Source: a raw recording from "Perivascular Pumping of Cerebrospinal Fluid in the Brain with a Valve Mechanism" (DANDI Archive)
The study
The authors imaged penetrating branches of the middle cerebral artery in living mice by two-photon microscopy, at two depths (0 and 100 µm), with whisker stimulation. They ask whether and how arterial wall motion could move cerebrospinal fluid along the spaces around these vessels.

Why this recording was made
It is one of many in the collection, not chosen for what it shows, and may be uneventful. It is recording 1 from a male C57BL/6JRj mouse (310, 104 days old), at 0 µm, the upper plane. FITC dye in the blood makes vessel lumens bright, so lumen width reports vessel diameter; the wall and surrounding fluid are not labelled. One grayscale panel: the round profile near the centre is the penetrating artery in cross-section; other vessels lie around it and are not identified. Baseline 0 to 30 s, whisker air puffs 30 to 60 s (protocol timing), no stimulus 60 to 91 s. The clip has 180 frames, each averaging 30 raw frames (about 0.5 s), so heartbeat pulsation is not resolved. Contrast is fixed, motion and bleaching are uncorrected, and the picture may be rotated or mirrored. Comb-like edges are a scan artefact. Scale not recorded; anaesthesia not stated.

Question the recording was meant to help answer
Does the artery's diameter or position change over the recording, and if so, when relative to the air puffs?

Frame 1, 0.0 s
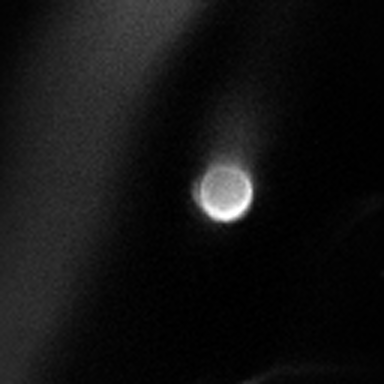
This penetrating artery carries blood from the middle cerebral artery's surface network down into the cortex. Smooth muscle around it holds a partly contracted tone that sets lumen width, and beyond the wall lies a fluid-filled perivascular space; both are unlabelled, so the dark surround cannot show where wall ends and fluid begins. In other work, whisker stimulation makes active neurons and neighbouring cells release nitric oxide, prostanoids and potassium, and endothelium carries hyperpolarization upstream. Muscle calcium then falls and arteries widen within seconds. A widening or shifting wall could displace the fluid beside it, so the air puffs at 30 s will test whether this one moves.

At rest, the artery is open and perfused, with a nearly circular, sharp-edged lumen. FITC travels in plasma, and the dimmer core inside a bright rim fits red cells crowding the centre and leaving a plasma-rich layer along the wall. That rim is thicker on one side, perhaps because flow is skewed where the vessel bends. The haze trailing from the opposite side is probably the out-of-focus segment joining it to the surface, and the broad dim band is probably a large pial vessel out of focus. One frame gives only baseline calibre, not its stability.

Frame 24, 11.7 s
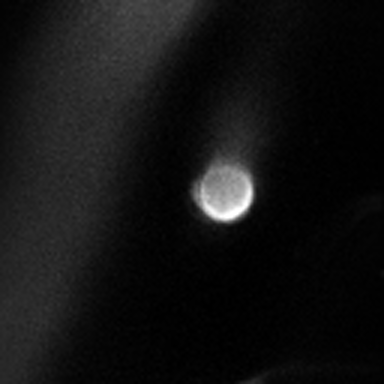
The artery is holding its resting tone: over nearly 12 s of baseline its lumen keeps essentially the same width and centre, with no sustained widening or narrowing that stands out from the small differences between neighbouring frames. Smooth muscle contraction is therefore probably balancing blood pressure steadily. In other work, arterioles also show slow spontaneous vasomotion, with cycles of roughly 10 s, but any such oscillation here is too small to see by eye.

The thick plasma-bright rim stays on the same side, so its cause is persistent, whether skewed flow or a tilted lumen. The opposite rim, next to the hazy segment, becomes less distinct, and the faint small vessels nearby dim slightly. A slight shift of the tissue in depth could explain both, so I would not read them as a wall response. A dim crescent on the artery's flank also persists, perhaps a side branch or a part of the lumen outside the focal plane.

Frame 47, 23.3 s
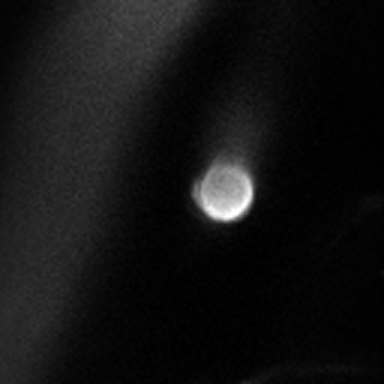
The artery is still holding its resting calibre late in the baseline: the width across its two sharp flanks and the position of its centre match those at 11.7 s to within about 1%, so smooth muscle tone is probably unchanged. Over 23 s, no slow vasomotion cycle large enough to see has appeared.

What varies is the side facing the hazy segment, where the lumen now blends into the haze and its rim is hard to trace. This blurring waxes and wanes between frames while the other edges stay put, so the wall is probably not bulging there. More likely the tissue moves slightly in depth, perhaps with breathing, bringing more of the sloping segment into the optical section. The small vessels nearby flicker without a consistent trend, and the large pial vessel keeps its brightness, so dye loss or bleaching is not distorting the lumen's edges. The sharp flanks are therefore the safer measure of any dilation once the puffs begin.

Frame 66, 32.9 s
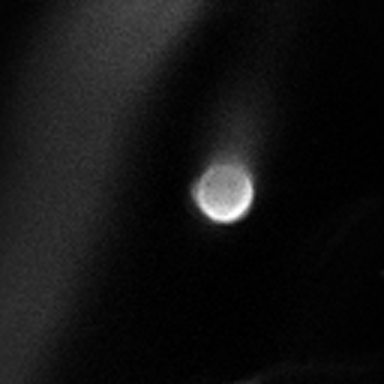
The artery is beginning to dilate just after the air puffs start. Its lumen holds baseline width through 32.4 s, then within half a second becomes roughly 6 to 7% wider across the flanks, far more than the earlier differences between neighbouring frames. A lag of about 2.5 to 3 s fits neurovascular coupling, in which smooth muscle probably loses calcium, relaxes and lets blood pressure push the wall out. Arousal or a startle response to the puff could also contribute.

The widening is uneven. The flank beside the dim crescent moves outward most, the thick-rimmed side moves less, and the opposite flank barely shifts, so the lumen's centre drifts slightly toward the crescent. The crescent's outer edge stays nearly put while the gap between them closes, which argues against simple sideways tissue motion, though a depth shift could add to the change. An expanding wall should press on the perivascular fluid, but that fluid is unlabelled. Later frames must show whether the widening persists.

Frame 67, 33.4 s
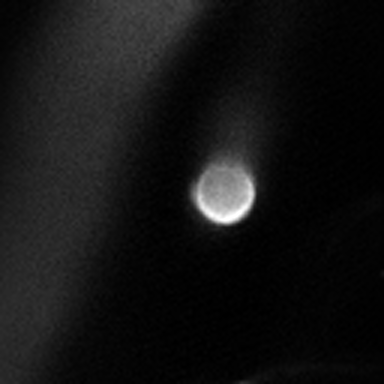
The artery keeps dilating, so the widening at 32.9 s was not a one-frame flicker. In the next half second the lumen gains roughly another 4 to 5% across its flanks, which fits smooth muscle still relaxing and yielding to blood pressure as the puffs continue.

The expansion now spreads round the vessel. The flank away from the crescent, which had barely shifted, and the thick-rimmed side both move outward most, while the crescent-side flank adds only a little. Flanks moving in opposite directions cannot come from sideways tissue motion alone. The earlier drift of the centre toward the crescent is therefore at least partly undone, and may have reflected brief tissue motion added to dilation, or a crescent-side wall that yielded slightly earlier than the rest.

The plasma-bright rim is now easier to trace around the lumen, including beside the haze, perhaps through a small depth shift or altered flow. The hazy side remains a poor gauge of wall motion. The growing lumen probably pushes the wall into the perivascular space, but fluid movement remains unseen.

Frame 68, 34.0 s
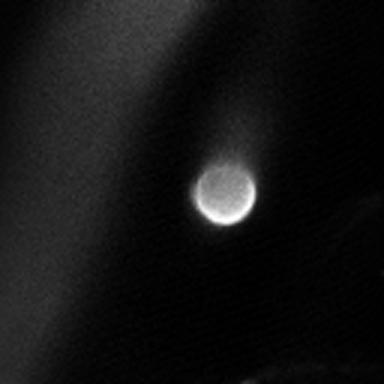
The artery is still widening at nearly the same pace: its lumen gains about 4% across the sharp flanks, after roughly 4 to 5% in the preceding half second, and now stands about 15% above baseline. Smooth muscle is therefore probably still relaxing under the continuing puffs, and nothing yet shows the dilation slowing.

Both flanks and the thick-rimmed side move outward by similar amounts, so the centre stays nearly in place across the flanks. That supports roughly symmetrical wall expansion, apart from the unreadable hazy side, and weakens the case for a lasting drift toward the crescent. The crescent remains beside the lumen as the gap between them narrows further.

The rim facing the haze blurs again while the flanks stay sharp, so its clearer outline at 33.4 s was probably a passing depth shift, not a lasting change in flow. Any fluid displaced by the wall remains unseen.

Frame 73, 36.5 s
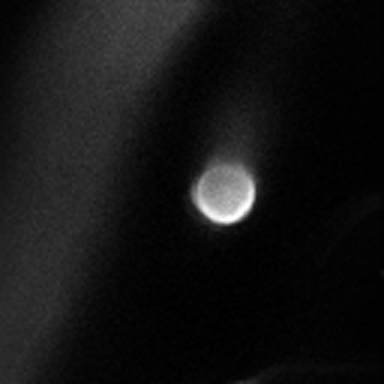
The artery has stopped widening and is already narrowing, although the puffs continue by the protocol. Its lumen stays near its peak for only about 1 s after 34.0 s, then shrinks in every frame from 35.0 to 36.5 s, falling from about 15% to about 11 to 12% above baseline. Each step is small, but together they exceed the frame-to-frame noise several times over, so smooth muscle is probably regaining tone. The fast phase of dilation lasted only about 1.5 s. In other work, 30 s of whisker puffs gave an arteriole peak within the first 5 s; under anaesthesia a plateau usually follows, whereas awake mice showed a further late dilation (PMC9780254). These frames cannot yet show which course this artery takes.

Both flanks and the thick-rimmed side retreat toward an almost unchanged centre, and the crescent separates a little more clearly from the lumen, which fits a narrowing better than sideways motion. The retreating wall should now slowly give space back to the perivascular fluid, though faster pulsation is averaged out.

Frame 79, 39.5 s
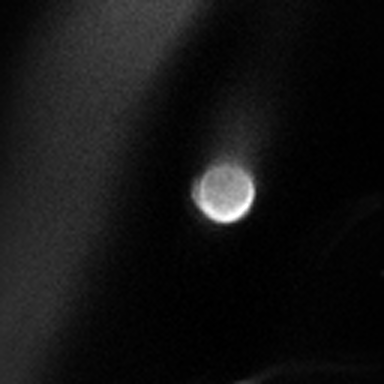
The artery is giving back much of its dilation while the puffs continue by the protocol, so the narrowing at 36.5 s was the start of a real recovery of tone. The lumen loses roughly 6 to 7% of its width across the sharp flanks, frame after frame with no pause, and by 39.5 s is only about 4 to 5% wider than baseline. Smooth muscle is recontracting more slowly than it relaxed, about 2% per second against nearly 10% per second on the way up. The neural response may be adapting, an initial arousal response fading, or noradrenaline adding constriction; these frames cannot separate those causes. The response so far is a transient that has not yet settled to a new level.

The crescent-side flank retreats most and the opposite one barely moves, so the lumen's centre drifts slightly away from the crescent. The crescent's outer edge stays put as the gap reopens, reversing the 32.9 s pattern. That lopsidedness was therefore probably not just brief motion; the wall may move unevenly, though a depth shift could contribute. Perivascular fluid could refill the vacated space, unseen here.

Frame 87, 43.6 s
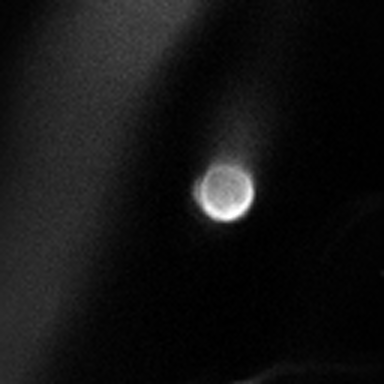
The artery completes its recovery from the first dilation while the puffs continue by the protocol. Over 4 s the lumen narrows by a further 3% or so across the sharp flanks, in small steps that all tend the same way, and by 43.6 s it is within about 1 to 2% of its baseline width. Smooth muscle has therefore probably regained nearly all its resting tone even though the whiskers should still be stimulated. The whole first dilation, from onset to near-complete recovery, took about 11 s. The neural drive may have adapted, the response may have reflected a brief arousal at puff onset, or constrictor signals may now balance the dilating ones; the lumen alone cannot say which.

Both flanks edge inward by similar small amounts and the thick-rimmed side settles back, so the centre drift seen by 39.5 s does not continue. The rim facing the haze is easier to trace again, probably another passing depth shift. The wall moves so slowly here that any displacement of perivascular fluid by it should be small.

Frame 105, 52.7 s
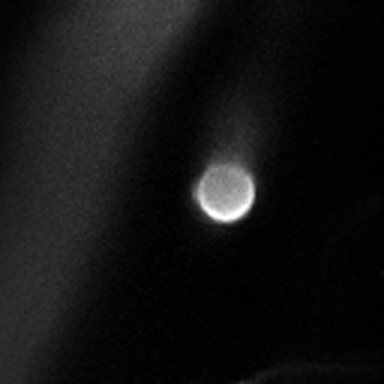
The artery rests close to its baseline width for most of this interval, then abruptly dilates a second time while the puffs continue by the protocol. From about 45 to 50.7 s its lumen stays within 1 to 2% of baseline, so no sustained dilation accompanies the middle of the stimulus. Widening begins at about 51 to 52 s, and by 52.7 s the lumen is roughly 9% above baseline, far beyond the preceding differences between frames. Smooth muscle has probably relaxed again, about 21 s into the puffs. Renewed arousal or whisking, or slow vasomotion, could drive this. So could a late phase of neurovascular coupling: in awake mice, smooth muscle calcium fell near 2.5 s and again 20 to 30 s into whisker puffs, with astrocytes supporting the late dilation (PMC9780254).

The crescent-side flank moves outward most, the opposite flank and thick-rimmed side only slightly, and the crescent's outer edge stays put as the gap closes. This repeats the 32.9 s pattern, so unequal wall displacement looks more likely. However, the faint small vessels dim at the same moment, so a depth shift may contribute, and later frames must show whether the widening lasts.

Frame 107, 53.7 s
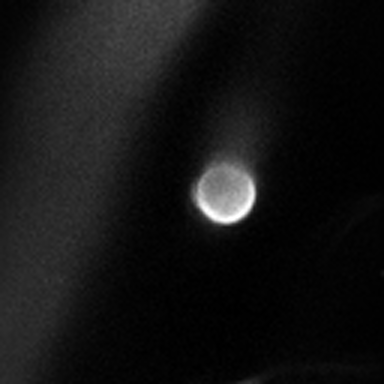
The artery keeps dilating, so the widening at 52.7 s was the start of a second dilation and not a passing focus change. The lumen gains about 3% more across its sharp flanks in 1 s, in two steps smaller than the abrupt one before them. It now stands about 12% above baseline, somewhat short of the first peak of about 15%. Smooth muscle can therefore still relax strongly late in the puffs, even after its tone had returned nearly to rest under the same stimulus. Renewed arousal or whisking, slow vasomotion, or a delayed phase of neurovascular coupling could each supply the extra drive.

Both flanks and the thick-rimmed side now move outward, and the centre barely shifts. As in the first dilation, a lopsided start is followed by more even expansion. The crescent's outer edge also edges outward, so it may be pushed by the wall, though faint vessels changing visibility suggest some depth shift. The wall is probably pressing on perivascular fluid again, unseen.

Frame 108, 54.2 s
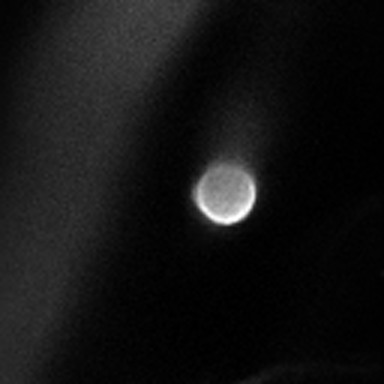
The artery's second dilation is slowing while the puffs continue by the protocol. The lumen gains only about 1% across its sharp flanks in this half second, like the step before it and well below the roughly 4% jump that opened the dilation. It is now about 13% above baseline, a little under the first peak. Smooth muscle relaxation has therefore probably nearly run its course, though one small step cannot show whether this is a plateau or a pause.

Both flanks stay nearly in place and the thick-rimmed side edges outward slightly, so the centre hardly drifts. The crescent now merges further with the lumen. However, the rim facing the haze blurs and the faint small vessels dim at the same moment, so a slight depth shift probably explains much of this, along with the somewhat thinner plasma-bright rim and more even core. With the wall almost still, it should be displacing little additional perivascular fluid.

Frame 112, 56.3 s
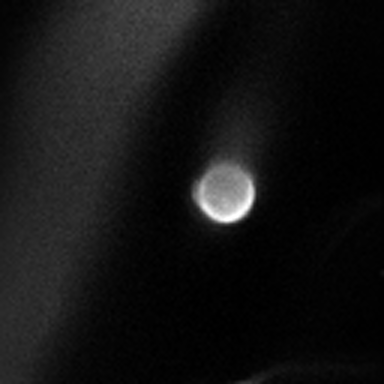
The artery is narrowing again about 4 s before the puffs are due to end, so loss of the stimulus cannot explain it. The levelling off at 54.2 s was the second peak. Its lumen holds that width through 54.7 s, then loses roughly 6% across the sharp flanks by 56.3 s, spread over several small steps. Smooth muscle is probably regaining tone, as after the first peak. Two brief dilations about 20 s apart, with a return to near baseline between them, show that a steady puff train did not produce a steady dilation. Bouts of arousal or whisking, slow vasomotion, or separate early and late phases of neurovascular coupling could each produce this; behaviour is not recorded here.

The crescent-side flank retreats most, the opposite flank and thick-rimmed side less, while the crescent's outer edge stays put and its gap reopens. This repeats the pattern of the first recovery and supports unequal wall movement, although a nearby small vessel brightens, so a depth shift may contribute. Perivascular fluid could be drawn back around the wall, unseen.

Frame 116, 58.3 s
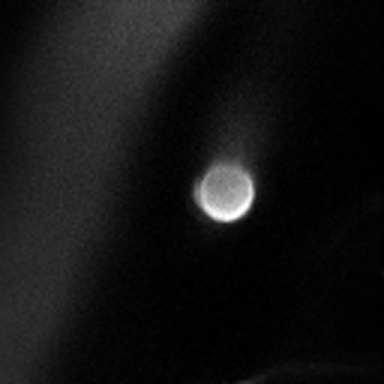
The artery keeps narrowing while the puffs should still be running, so the fall from its second peak is a sustained recovery of tone. The lumen loses roughly 4 to 5% more across its sharp flanks in 2 s, through small steps all tending the same way. Smooth muscle is probably recontracting gradually. The artery is now only about 2 to 3% wider than baseline, close to the near-resting level it held between the two dilations, so whatever drove the second one has probably largely faded.

The crescent-side flank retreats most, the thick-rimmed side next and the opposite flank least. The crescent's outer edge now also edges inward by no more than the lumen flank. That edge may be relaxing back after being pushed outward near 53.7 s, though a small depth shift could contribute. Whether perivascular fluid follows the retreating wall remains unseen.

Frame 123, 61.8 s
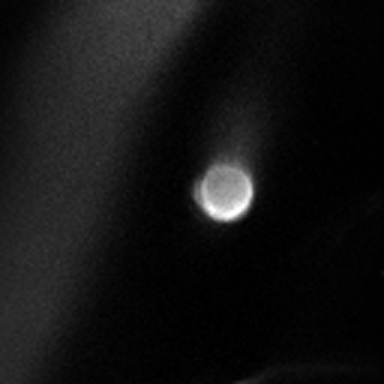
The artery regains its baseline width at about 59.8 s, just as the puffs reach their scheduled end at 60 s, and shows no abrupt change at that point. Its lumen loses about 2 to 3% across the sharp flanks between 58.3 and 59.8 s, then less than 1% more by 61.8 s. The recovery from the second peak was therefore complete while the puffs should still have been running. Smooth muscle had already returned to resting tone, so stimulus offset cannot be credited with the narrowing, and there was almost no dilation left for it to end.

Both flanks move inward by similar small amounts and the thick-rimmed side edges in slightly, so the centre barely shifts. The crescent's outer edge holds, leaving it more distinct from the lumen. The bright rim broadens toward the crescent side, perhaps through a small depth shift or altered flow. Any refilling of the perivascular space should be slow, and remains unseen.

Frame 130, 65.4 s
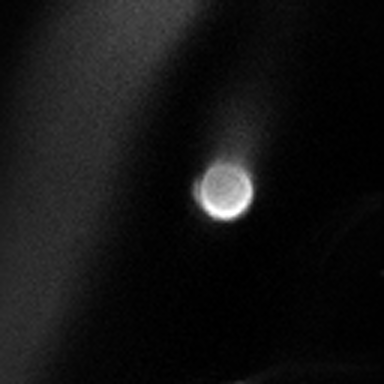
The artery holds its resting width for about 3.5 s after 61.8 s, roughly 5 s past the puffs' scheduled end. Across the sharp flanks, lumen width stays within about 2% of baseline apart from small fluctuations. Smooth muscle tone is therefore probably steady, and no distinct constriction follows stimulus offset, even allowing a few seconds for neurovascular delay. Because the dilation had already gone before the puffs ended, there was little left to lose.

What does change is the artery's place in the optical section. From about 63 s the thick-rimmed edge moves toward the hazy segment, by about 3% of a diameter by 65.4 s, and the crescent drifts the same way. The hazy side also brightens, so this is probably slight tissue motion with a depth shift along a sloping vessel, not local wall contraction. Real motion of that kind would carry the artery and its perivascular space together, whereas the steady calibre suggests little slow fluid displacement by diameter change.

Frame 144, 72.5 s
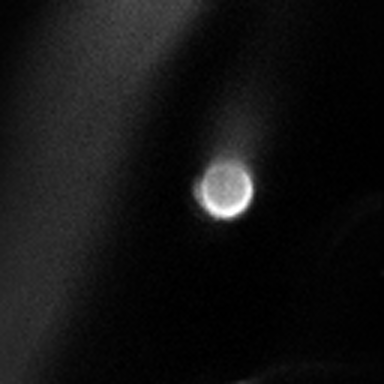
The artery holds its calibre at about 12 s after the puffs' scheduled end, so smooth muscle tone is probably at a resting balance. Across the sharp flanks the lumen wanders within about 2 to 3% of baseline over 7 s, and neither a third dilation nor a clear post-stimulus constriction has appeared. The second peak came about 20 s after the first; a regular cycle of that length would bring another near now, so the next few seconds are a useful test of vasomotion.

The artery's profile continues its slow shift toward the hazy segment. The thick-rimmed edge has moved about 6% of a diameter from its baseline position, most of it by 70 s, and the haze-facing edge and crescent follow by less, so the centre has shifted by about 4%. The shift levels off without reversing, and the haze brightens as it happens. A slow drift in depth along the sloping vessel fits this better than wall contraction, though true displacement of the artery cannot be excluded. The gap beside the crescent also fills in without the lumen widening, so gap closure alone is a weak sign of dilation.

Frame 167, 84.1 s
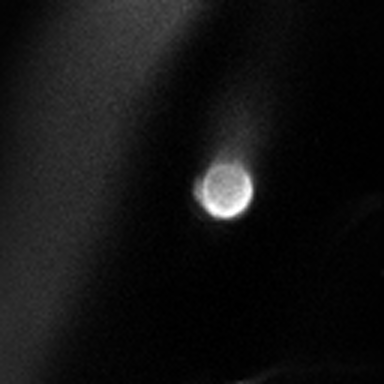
The artery stays near its resting calibre, and the expected third dilation does not come. A regular 20 s cycle would have peaked near 74 s, yet lumen width only returns to baseline then, and no widening stands out through 84.1 s. The earlier dilations lasted 8 to 11 s, so a similar one should have been noticed. With the quiet baseline, this weakens regular vasomotion as the cause and favours a drive present mainly during the puffs, such as sensory input with bouts of arousal or whisking. An irregular oscillation remains possible.

Across the sharp flanks, the lumen stays within about 3% of baseline until 83 s, then narrows by 3 to 4% in about 1.5 s, ending roughly 4% below baseline. Smooth muscle had already regained its resting tone, so this would be a slight constriction below rest if it is real. The crescent-side flank alone accounts for it, while the opposite flank, the thick-rimmed edge and the crescent's outer edge hold still. A one-sided step, with a clearer rim facing the haze, suggests that a small depth shift contributes. Slow fluid displacement by the wall should be minimal here.

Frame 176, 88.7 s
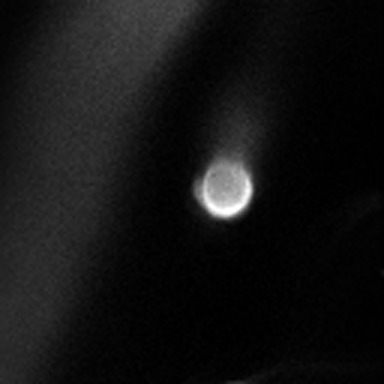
The artery holds its calibre to nearly 29 s after the puffs' scheduled end: across the sharp flanks its width and centre match those at 84.1 s. Smooth muscle tone is probably steady again. The slight narrowing at 84.1 s has neither deepened nor reversed, so the lumen remains about 4 to 5% below baseline, from a small late constriction or a lasting change in the optical section.

Only the side facing the haze changes, where the lumen stretches into the sloping segment and its rim fades, while the thick-rimmed edge stays almost in place. The faint small vessels dim too, so a slight depth shift is the likelier cause, not dilation along one axis.

Over the recording, the clear diameter changes are two dilations, both during the puffs, the first starting within about 3 s of onset. The artery's profile also lies about 4 to 5% of a diameter closer to the haze than at baseline, a lasting shift not much smaller than each flank's travel during dilation. The timing of the dilations supports a stimulus-related drive, though one trial cannot separate sensory input from arousal, and fluid movement was never visible.

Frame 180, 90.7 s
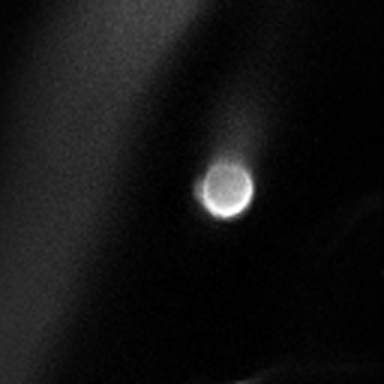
The artery ends the recording with its calibre unchanged, about 30 s after the puffs' scheduled end. Across the sharp flanks, lumen width differs by only about 1% from 88.7 s, within the flicker between neighbouring frames, and the thick-rimmed edge, crescent and centre stay nearly in place. Smooth muscle tone is therefore probably steady, with no late dilation or constriction beginning.

The stretch toward the sloping segment seen at 88.7 s has gone: the rim there is traceable again and a faint small vessel nearby is clearer. Such a quick reversal while the flanks hold still supports a passing depth shift, perhaps from breathing, rather than wall movement. The jagged edges are a scan artefact, so they do not report the wall's shape.

With calibre and position both steady, slow wall motion should be moving little perivascular fluid now. Pulsation could still move some, but it is averaged out here.

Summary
This penetrating artery carries blood from the surface network into the cortex, and smooth muscle tone sets its width. In other work, whisker stimulation relaxes that muscle through neuronal and endothelial signals. Here calibre held steady through the baseline, within about 2%, then widened abruptly after 32.4 s, 2.5 to 3 s into the puffs. By 34.0 s the lumen was about 15% wider than baseline across its sharp flanks. It held that for about 1 s, then narrowed continuously and was within 1 to 2% of baseline by 43.6 s, with no dilated plateau. A second dilation began at about 51 to 52 s, peaked at about 13% near 54.5 s, and was gone by 59.8 s, before the puffs were due to end. The lumen then stayed near baseline until about 83 s and ended about 4% narrower. Meanwhile, from about 63 to 72 s, its profile shifted toward the hazy segment and stayed there. The expanding wall probably displaced perivascular fluid, but that fluid is unlabelled and pulsation is averaged out.

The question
Diameter is answered clearly for this trial. The artery dilated twice during the puffs, peaking near 34 to 35 s and 54 to 55 s, and returned close to baseline in between and again before the puffs ended. The cause is only partly answered, because arousal and sensory drive cannot be separated. Position is partly answered. The centre moved only about 2% of a diameter at either peak, but after 63 s it moved about 4 to 5% closer to the haze and did not return. Nearby vessels moved less, yet a focus shift along a sloping artery would look the same.

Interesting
First, the artery dilated twice during one continuous stimulus, with near-complete recovery between. Bouts of arousal or whisking, irregular vasomotion, or a late astrocyte-supported phase of neurovascular coupling, seen 20 to 30 s into whisker puffs in awake mice (PMC9780254), could explain the second. Other recordings argue against a fixed stimulus-locked second phase: at this plane, another trial in this animal shows only the early dilation, while a deeper trial shows a second peak near 48 s. A deeper artery in another mouse peaks near 35 and 52 s, and more weakly near 70 s after the puffs, so irregular vasomotion cannot be excluded. The two peaks are certain, their cause is not. Repeated trials with whisker and pupil video, plus unstimulated controls, would test this.

Second, both dilations began mainly at the crescent-side flank, although expansion was fairly even by the peaks, except on the hazy side, whose edge is unreliable. Local muscle or surroundings may yield earlier there, and the crescent may be a side branch. Confidence is low to moderate, since depth shifts coincided. Labelled smooth muscle and fast volumetric imaging would separate these.

Third, the artery's late shift and its final narrowing came about 10 s or more apart, so they may have different causes. The shift could be real wall displacement or focal drift to another level; drift seems likelier, because the haze brightened as the thick-rimmed edge moved further than the crescent and neighbours. The narrowing came from one flank only, so it could be slight constriction or a further focus change. Repeated z-stacks with a fixed tissue label, and longer recording after the puffs, would decide.

